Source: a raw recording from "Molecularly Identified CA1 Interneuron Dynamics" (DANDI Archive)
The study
The authors image inhibitory interneurons in hippocampal area CA1 by 3D two-photon calcium imaging in head-fixed mice on a voluntary treadmill, and identify subtypes by molecular markers where possible, to relate their activity to behaviour.

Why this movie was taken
It is one of many single-cell recordings from random foraging sessions, not chosen for what it shows. Awake male mouse tg19, 60 days old; GCaMP6f (excitation 920 nm) brightens as calcium rises with activity. One greyscale panel: a 46 x 25 pixel patch around the cell body of one interneuron of unknown subtype, enlarged 10-fold. The clip runs 0 to 119.3 s, 174 frames, about 0.69 s apart, each averaging 4 raw frames (excerpt of raw frames 2415-3110 of 5211). Runs (over 2 cm/s): 15-29, 61-66, 73-77 and 94-109 s; fastest 4 s mean about 11 cm/s. Water: 25, 62, 64, 77, 78, 100, 103 s. Scale not recorded. Smoothed 0.8 px, fixed contrast, gamma 0.85; no motion or bleaching correction stated, so shifts of the tissue or focus may alter brightness. Fine flickering speckle is photon noise. The picture may be rotated or mirrored.

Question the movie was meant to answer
Does this interneuron's calcium signal vary with running, rest or water delivery, and if so how?

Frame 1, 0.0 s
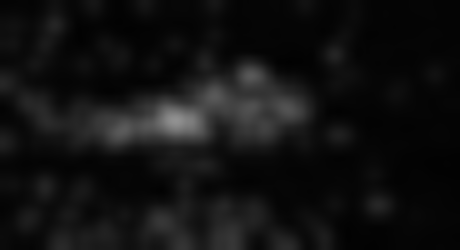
This interneuron is one of the GABA-releasing cells that restrain and time the pyramidal cells of CA1. Excitation from pyramidal cells and from outside CA1, inhibition from other interneurons, and neuromodulators such as acetylcholine together set its firing. Each spike opens voltage-gated calcium channels, and the calcium entering binds GCaMP6f, which brightens within tens to hundreds of milliseconds and fades over roughly a second, so at 0.69 s per frame we follow firing rate rather than single spikes. In another imaging study of CA1, well over half of parvalbumin and somatostatin interneurons grew more active with running speed and only about 4-5% less active (PMC10808551). This cell's subtype is unknown, so either response is possible, and the coming runs and water rewards will test which applies.

The mouse is now at rest, and the cell shows a modest signal, well below the top of the display range, which suggests low to moderate calcium, although one frame cannot define a baseline. The tapered, patchy body is probably one elongated soma that narrows toward a process at one pole, though a thick proximal dendrite could form the narrow half. The brightest patch may be photon noise, or hold more indicator or more in-focus cytoplasm, rather than more calcium. The faint mass beside the cell is probably neighbouring processes or a second, dimmer cell body.

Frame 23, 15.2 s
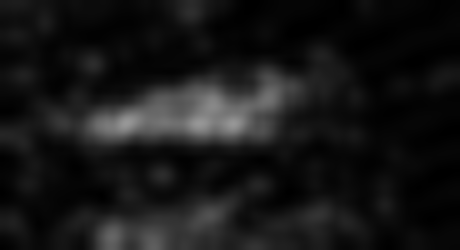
Through the first 10 s of rest, the interneuron holds a low, steady calcium signal with no clear transient. This fits low or steady firing, since GCaMP6f's resting fluorescence and sustained slow spiking look alike here. From about 10 s its signal creeps upward, averaging some 15-20% higher by 10-14.5 s, while the treadmill is still. If real, this small rise means that excitatory drive or arousal builds before running begins, but it is little larger than the flicker between frames.

At 15.2 s, just as the mouse starts to run, the soma is brighter along most of its length, about 50% above its early resting level. A cell-wide calcium rise would look like this if excitatory or cholinergic drive at running onset raised its firing. However, the neighbouring structures brighten in the same frame by a similar proportion, so running may have moved the tissue and changed which part of the cell is in focus. One frame cannot separate these; a rise lasting through the run would favour firing.

The bright patch I noted at 0 s does not stay in place, so it was probably largely photon noise rather than locally concentrated indicator.

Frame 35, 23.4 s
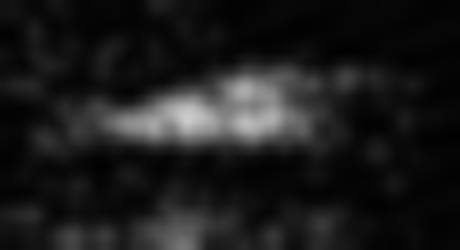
The interneuron's calcium rises in two stages in this run, so its firing probably increases a little early and much more later. The peak at 15.2 s did not last, and the neighbouring structures had brightened with it, so tissue movement or noise probably added to it. From 17 to 21 s, however, the soma stays about a third above its early resting level. It then climbs from 21.4 s, some 6 s into the run, and by 23.4 s its signal is a little over twice the resting level, the highest so far.

A rise along the whole soma over more than one second fits calcium entering during sustained spiking. The neighbouring structures also brighten at 22.8 and 23.4 s, so a focus change or a general rise in local activity may contribute here.

The rise precedes the water at 25 s, so delivery cannot have triggered it. Stronger pyramidal-cell input, slowly building cholinergic drive, changing speed or reward anticipation could each explain the delay; these frames cannot separate them.

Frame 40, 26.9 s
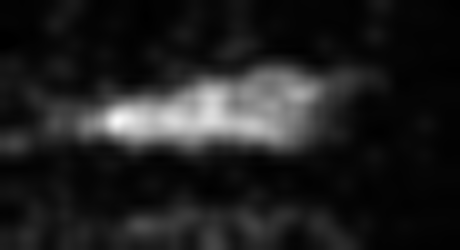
The interneuron's calcium keeps building through the later part of this run, so it is probably sustaining or increasing its firing rather than giving one brief burst. After a pause at 24.1 s, when the tissue also shifts, its signal rises in each following frame and by 26.9 s is about three times the early resting level. With spikes arriving faster than calcium is cleared and GCaMP6f unbinds, the signal would accumulate like this. The neighbouring structures fluctuate but do not climb with it, which now favours this cell's own activity over a general optical change.

Water comes at about 25 s, but the climb was already under way, and no abrupt step marks delivery. Reward may add to the drive, yet running continues, so the two cannot be separated here.

The dim-centred ring at 24.1 and 25.5 s could be the nucleus, from which GCaMP6f is largely excluded, but photon noise can produce such patterns in single frames. The broad and narrow halves of the soma gain by similar proportions, so calcium appears to rise throughout it.

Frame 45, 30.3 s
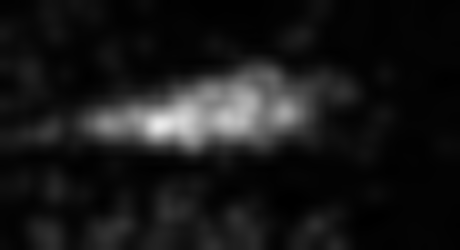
The interneuron keeps its calcium high to the end of the run, then begins to come down, so its firing was probably sustained until around the stop. The cell is slightly dimmer from 27.6 to 29.0 s than at 26.9 s, but still well above its resting level, so the climb has levelled off. This plateau suggests calcium entry roughly balanced by pumping and buffering.

At 29.7 s, just after running stops at about 29 s, the cell is still bright, and by 30.3 s it is dimmer along most of its length, about 15% down. GCaMP6f's slow unbinding could carry the signal briefly past the last fast spikes, though one dimmer frame could also be noise or the tissue resettling. A continued fall during rest would tie the activity to running more firmly.

Both halves of the soma hold similar proportions of the signal through the plateau, which again suggests calcium entry throughout the soma rather than at one pole.

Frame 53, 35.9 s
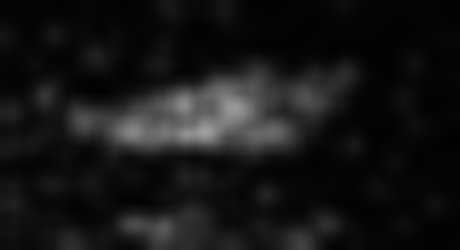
The interneuron's calcium falls through the first seconds of rest, so its firing probably winds down after the run. At 31.0 s, about 2 s after the stop, the soma is no brighter than at 30.3 s, so the dimming there was the start of a real decline. The cell then fades unevenly, to about two thirds of its plateau level by 34 s and less by 35.9 s, yet it remains well over one and a half times as bright as before the run. The neighbouring structures do not fade in step and brighten slightly, which favours a fall in this cell's calcium over a general optical loss, though a focus change cannot be excluded.

This decay takes several seconds, far longer than GCaMP6f unbinding, with a half-time of about 60 ms at body temperature in vitro (PMC5138832). Spiking probably tapers as excitatory or cholinergic drive fades; strong calcium buffering, known in some interneuron subtypes, could also slow it. The fall strengthens the link to running, but fading reward-related drive would look similar.

Dim spots within the cell keep changing place, so any nucleus remains unidentified.

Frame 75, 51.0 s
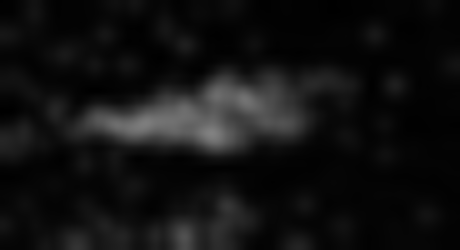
The interneuron's calcium declines in two steps during this rest but does not return to where it began, so its firing probably falls to a low rate, still above that before the first run. From 36 to 44 s the signal holds a plateau, a little under twice the early resting level, then drops from about 45 s and settles by 50 s about a third above it. The neighbouring structures look somewhat brighter at 40.7 s, so focus may add to the plateau, but it lasts 8 s and is more than a brief fluctuation.

Calcium pumps and GCaMP6f unbinding should finish within a few seconds, so a decline still under way some 16 s after the stop suggests residual spiking that fades with arousal or cholinergic tone. Slow release of calcium from buffers, or a drift in focus, could also contribute. Falling calcium in sustained rest argues against a rest-active cell; the run at 61 s will test whether the rise repeats.

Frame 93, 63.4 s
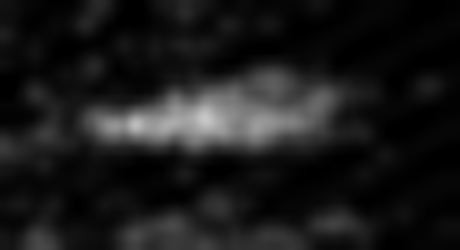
The interneuron's calcium rises again around the second run, so its firing is probably increasing. The cell stays at its settled resting level to about 56.5 s, is modestly brighter from 57 to 61.4 s, and climbs from 62.1 s to reach about 60% above that resting level at 63.4 s, some 2 s into the run.

The small early gain precedes running, while the treadmill is still, so slow movement of the belt does not explain it. Cholinergic axons recorded in mouse cortex become active before walking starts, as the animal's arousal and facial movements increase (PMC10238096), and a similar input could excite this cell. The neighbouring structures do not brighten during the early gain, which argues against a general optical change, though a focus shift confined to this cell remains possible.

The larger climb comes sooner after run onset than in the first run, but also coincides with water at 62 s, so reward could contribute here. At 63.4 s the neighbouring structures are briefly brighter, so that frame is less certain. A rise sustained over the next frames would strengthen the case for firing.

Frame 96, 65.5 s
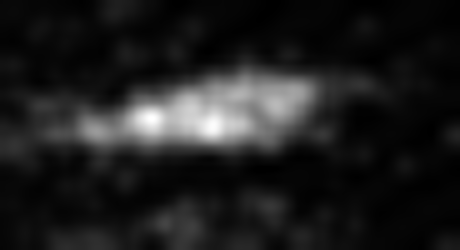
The interneuron's calcium climbs further and stays high through the second half of this run, so its firing has probably increased again, as it did in the first run. The soma brightens by about a quarter at 64.1 s and reaches the level of the first run's peak by 65.5 s, while the neighbouring structures become no brighter. That mismatch weakens my concern at 63.4 s about a general optical change, although movement as the mouse runs may still add to the gain.

The cell reaches this level about 4 s after run onset, compared with about 12 s in the first run. Earlier reward, residual calcium or arousal from the first run, or faster early running could each shorten the delay. Water at 62 and 64 s falls within the rise, and the step at 64.1 s coincides with the second delivery, so running and reward remain entangled. The two intense spots at 65.5 s are not held in place from the preceding frames and are probably noise rather than local calcium entry.

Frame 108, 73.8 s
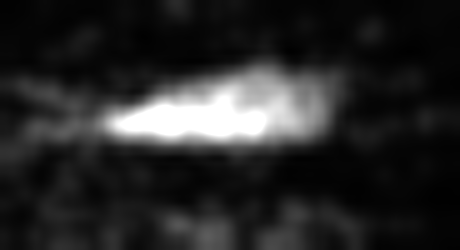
The interneuron keeps its calcium high after the second run stops, then probably fires a strong burst as the third run begins. Its signal goes on rising past the stop at 66 s to a peak at 67.6 s, slightly above the first run's maximum, eases by about 15% from 69 s, and is back at that level by 72.4 s. The cell had already faded by a similar time after the first run. Lingering arousal, cholinergic tone, or consumption of the water from 62 and 64 s may be keeping it spiking, so its activity does not simply track speed.

Calcium then jumps by about a fifth from 73.1 to 73.8 s to the highest level so far, saturating nearly a third of the soma, so the true peak is hidden. The neighbouring structures also brighten, by a similar proportion of their much fainter signal, so tissue movement or wider network activity may contribute.

No water has come since 64 s, so a new delivery did not trigger this jump, although anticipation of the next remains possible. It comes within about 1 s of run onset, and the first part of the rise, at 72.4 s, may slightly precede it. This favours a drive linked to running or to the arousal before it, acting on a cell already partly excited.

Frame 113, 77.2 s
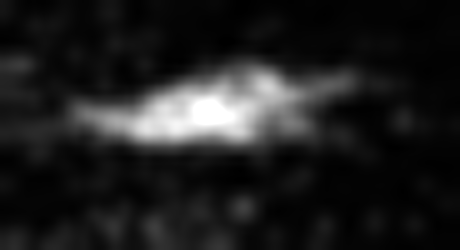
The interneuron probably fires strongly through the first half of this short run, then begins to slow before it ends. Its calcium stays near its maximum from 73.8 to 75.9 s, so the jump at 73.8 s began a sustained response rather than one isolated burst. The small dip at 74.5 s is no larger than flicker. The neighbouring structures fade back while the cell stays high, which now favours calcium entry in this cell over movement.

From 75.9 to 77.2 s its signal falls in each frame, to about a fifth below the peak, though it stays far above rest. Drive may be weakening as the mouse slows, or focus may have changed. Water at about 77 s brings no immediate jump, but it is too recent to judge.

Thin processes show at both ends of the cell, which supports an elongated soma with dendrites at opposite poles. Several CA1 interneuron subtypes share this shape, so it does not identify the cell.

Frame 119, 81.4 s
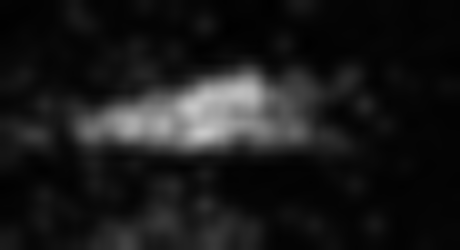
The interneuron probably keeps firing for about 2 s after the mouse stops, then slows. Its calcium holds level from 77.2 to 79.3 s, about a fifth below the peak at 75.2 s, so the weakening from 75.9 to 77.2 s was a lasting step down rather than a flicker. The signal then drops from 80.0 s and by 81.4 s is about a quarter below that plateau, though it remains far above its resting levels. Three successive lower frames make the fall reliable, and the neighbouring structures do not dim to match, which favours falling calcium in this cell.

The lag is similar to that after the first run, when calcium began to fall 1-2 s after the stop. GCaMP6f unbinding and calcium clearance explain part of it, but a plateau this long suggests spiking outlasts movement, perhaps through lingering arousal or cholinergic drive.

Water at 77 and 78 s brings no added rise, arguing against a strong excitatory response to delivery itself. Reward or licking could still have prolonged the plateau, or balanced the loss of running-related drive.

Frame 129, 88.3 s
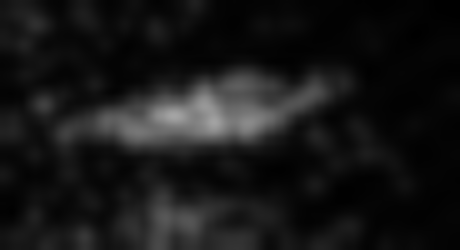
The interneuron's calcium completes its fall by about 84 s, some 7 s after the stop, and then holds steady, so its firing has probably dropped to a low rate. The signal roughly halves from the plateau at 79.3 s to 84.1 s, and from 84 to 88.3 s it shows no further trend. It levels off above the floor reached before the second run, so each rest so far has left the cell somewhat brighter than the one before.

This fall, with a time constant of about 3 s, is faster and smoother than the decline after the first run, but still slower than GCaMP6f unbinding. Tapering spikes or slow calcium clearance could explain it. The shorter third run may have built up less lasting drive. The water at 77 and 78 s leaves no delayed rise here.

At 88.3 s the soma looks slimmer and a process at one pole is clearer, so the focal plane may have shifted. The neighbouring structures are slightly brighter in these last seconds, yet the cell's calcium does not change with them.

A dim-centred rounded area reappears in the broader end at 82.8, 83.4 and 86.2 s, which could be the nucleus, although noise can look similar.

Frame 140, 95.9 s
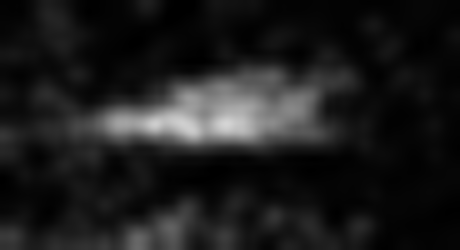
The interneuron's firing probably stays low through the rest of this pause and may begin to rise with the fourth run. From 88.3 to 94.5 s its calcium holds at a low to moderate level. The small gains at 89.6, 91.0 and 93.1 s, with a dip at 92.4 s, are no larger than flicker, so the decline after the third run has largely levelled off.

At 95.9 s, about 2 s after run onset, the soma brightens along much of its length, most strongly along one edge. Excitatory or cholinergic drive recruited by running could produce this. Water last came at 78 s and is next due at 100 s, so delivery cannot explain the gain, though anticipation could.

The evidence is still one frame. The outline has changed and the structures below have shifted, so tissue movement may contribute, as it may have in the brief brightening at 15.2 s. A rise that lasts before the water would be a cleaner test of running-related drive.

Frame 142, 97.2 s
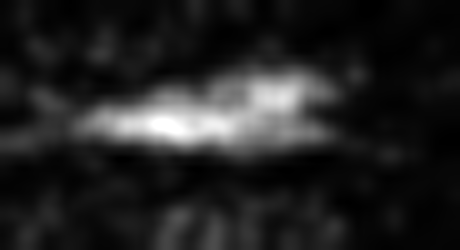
The interneuron's calcium keeps climbing as the fourth run gets under way, so its firing has probably increased and the gain at 95.9 s was more than a passing flicker. The soma brightens again by similar steps at 96.5 s and 97.2 s, about 3 s into the run, when its signal is nearly twice that of the preceding rest and part of it reaches the top of the display range. The neighbouring structures were also brighter at 95.9 and 96.5 s, but they fade at 97.2 s while the cell goes on rising, which favours calcium entry in this cell.

This rise comes before the water at 100 s and nearly 20 s after the last delivery, by which time calcium had settled low. Neither fresh reward nor a carried-over response explains it easily, so running-linked excitation or cholinergic drive becomes more likely, though reward anticipation remains possible.

The gain is uneven: the broader end brightens in only part of its width and the outline changes between frames, so movement during running probably adds to the pattern.

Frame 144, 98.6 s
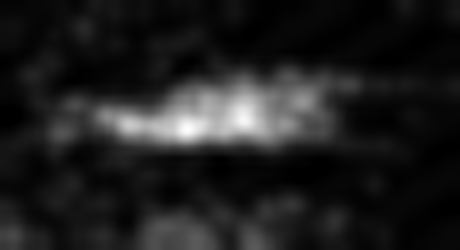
The interneuron holds its raised calcium through the first 4 to 5 s of the fourth run, so its faster firing probably continues, though it no longer climbs. The brightest part seen at 97.2 s is gone at 97.9 s, when the soma is more even along its length, and at 98.6 s two different spots stand out. That peak was therefore probably partly noise or movement, while the cell as a whole stays above its level during the preceding rest.

The elevation has now lasted from 95.9 s and still precedes the water at 100 s, which passes the test I set there: delivery is not needed to start the response. Running-linked excitation or cholinergic drive remains the likeliest cause, with anticipation still possible.

The outline keeps changing, and a rounded structure below, perhaps another cell body, is clearer at 98.6 s. The focal plane has probably shifted, so small changes in this cell's brightness should not be read as changes in firing.

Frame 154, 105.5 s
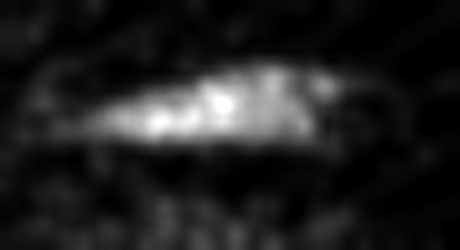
The interneuron keeps firing through the middle of the fourth run and probably fires faster toward its later part. After little change to 100.7 s, the soma is brighter and fuller along its length at 102.1 and 103.4 s, then brightest at 104.1 s and still high at 105.5 s. The levelling I described at 98.6 s was therefore a pause in the climb. The structures below do not brighten in step, which favours calcium entry in this cell, although its changing outline means focus may add to the gain.

A slow build-up over several seconds of running recalls the first run, and could reflect mounting excitatory or cholinergic drive, or calcium accumulating during sustained spiking.

Water at 100 s brings no abrupt step. The gain at 104.1 s follows water at 103 s by about a second, so reward may contribute, but the rise had already resumed by 102.1 s and one brighter frame cannot show a separate reward response.

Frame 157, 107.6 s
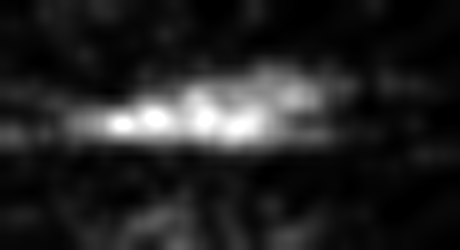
The interneuron probably keeps firing fast into the last seconds of the fourth run. Its soma is slightly dimmer and more even at 106.2 s, then brightens again, reaching the top of the display range near the narrower pole at 106.9 s and in several spots along that half at 107.6 s. The structures below gain little, so calcium in this cell has probably stayed high rather than the light collection improving. The dip is too brief to show a pause in spiking.

High calcium more than 4 s after the water at 103 s, while the mouse still runs, fits a continuing running-linked drive better than a brief reward response, although licking or drinking could prolong the effect.

The gain is not uniform: the broader end is dimmer at 107.6 s than the rest, and the soma looks slimmer. The focal plane has probably shifted, and the bright spots do not persist between frames, so I would not read them as local calcium entry. The stop at 109 s will test whether the slow decline recurs.

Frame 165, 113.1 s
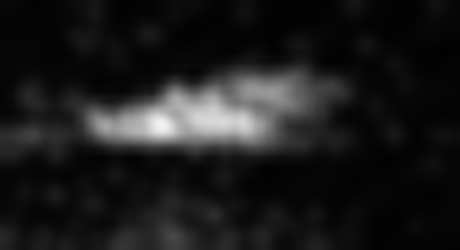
The interneuron probably fires hard to the end of the fourth run, then slows gradually once the mouse stops. Its calcium is highest for this run at 108.3 to 109.0 s, saturating part of the soma, though the third run's peak was higher. It is still high at 109.6 s, just after the stop. The soma is then slightly less bright but holds a plateau from 110.3 to 112.4 s, and dims by about 14% at 113.1 s, some 4 s into rest.

This lag resembles those after the first and third runs and is too long for GCaMP6f unbinding alone, so spiking probably outlasts movement as arousal or cholinergic drive fades; slow calcium clearance could add to it. After the third run, fresh water might have prolonged the plateau. Here the last delivery was 6 s before the stop, so fresh reward is not needed, though continued licking remains possible.

The neighbouring structures hardly change through the plateau and the final dimming, which favours falling calcium in this cell, although one lower frame needs confirmation.

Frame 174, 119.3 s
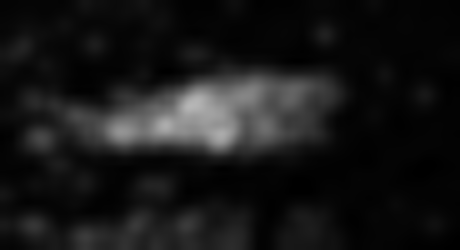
The interneuron's firing probably tapers again through this rest, as it did after the first and third runs. Calcium holds its lower level to 114.5 s, so the dimming at 113.1 s was the start of a real decline. It is more moderate from 115.9 to 118.6 s, and dimmest at 119.3 s, about 10 s after the stop and roughly half its peak, but still about twice its level at the start of the clip. The neighbouring structures do not fade with it, which favours falling calcium over a general loss of light, though that last step is one frame.

Across the clip, calcium rose around all four runs. It fell during rest after the first, third and fourth, over times from about 5 s to more than 15 s, but stayed high through the 7 s pause after the second. Each long rest settled above the one before, so the cell's excitation or its calcium load seems to carry over from run to run. Water brought no consistent step. In the first, third and fourth runs the rise began before that run's water. A drive linked to running or arousal, excitatory or cholinergic, therefore explains this cell best. Anticipation, licking and movement-related focus shifts remain possible contributors, and the subtype stays unknown.

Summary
This CA1 interneuron releases GABA onto its targets when excitatory input and neuromodulators make it spike. Spikes admit calcium, which GCaMP6f reports after smoothing over about a second. Calcium was lowest at rest before the first run (0-10 s). It was slightly raised early in that run, climbed steeply from 21.4 s to about three times rest at 26.9 s, and fell in two steps to 50 s, settling about a third above its starting level. It rose again around the second run, slightly from 57 s and steeply from 62 s, peaked at 67.6 s, after the stop, and stayed high through the 7 s pause. At the third run it jumped to its maximum (73.8-75.2 s), saturating the display, then fell between 80 and 84 s to a level above both earlier rests. In the fourth run it rose from 95.9 s, peaked near 109 s and tapered to 119.3 s. Neighbouring structures were only slightly brighter during runs and did not follow the slow rises and falls, so firing probably rose with movement and outlasted it. Running-linked glutamatergic excitation or cholinergic drive could do this, but neither was measured. Focus shifts limit how far small changes can be trusted.

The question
Largely yes for running, not clearly for water. Calcium rose around all four runs and was lower in sustained rest: compare 0.0 and 51.0 s with 77.2 and 97.2 s. The cell therefore looks run-active, but it follows recent running better than momentary speed: large rises lagged onset by up to 6 s, and declines took from about 5 s to more than 15 s. Rest did not restore the starting level: at 119.3 s the signal was still about twice that at 0.0 s. In two other recordings from this mouse, a cell of the same shape, probably the same one, also brightened with running and decayed over 10-20 s of rest; in one it stepped up at run onset, before any water. Water caused no consistent step: rises at 21.4, 73.8 and 95.9 s preceded that run's delivery, and water at 77-78 s added no visible rise. The step at 64.1 s coincided with water, so a small or slow reward effect remains possible, because every delivery fell during or just after running. Four runs, uncorrected movement and display saturation prevent a firm measure of speed dependence.

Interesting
First, calcium outlasts running. It began to fall 1-3 s after the first and third stops, held a plateau for over 3 s after the fourth, and kept rising briefly after the second. GCaMP6f unbinds in well under a second at body temperature (PMC5138832), so spiking may persist with arousal, or strong buffering may slow clearance. I am fairly confident of the lag, not its cause; pupil and acetylcholine-sensor imaging, or voltage recording of spikes, could separate these.

Second, the signal built up from run to run: resting levels rose from before the first run to after it and again after the third, and later runs reached a given level sooner (about 12 s in the first run, 4 s or less later). Residual excitation or undrained calcium may prime the cell. Confidence in the rising baseline is moderate, since slow focus drift could add to it, and in priming low, since speed and reward differ between runs. Many runs, matched for speed and sorted by preceding rest, with some unrewarded, would test this.

Third, the soma is elongated, with thin processes at opposite poles, seen at 73.8 and 77.2 s. This could reflect a bipolar or horizontal interneuron sampling particular input layers. The shape is fairly certain, the subtype unknown; a structural z-stack with layer position, followed by marker staining, could identify it.

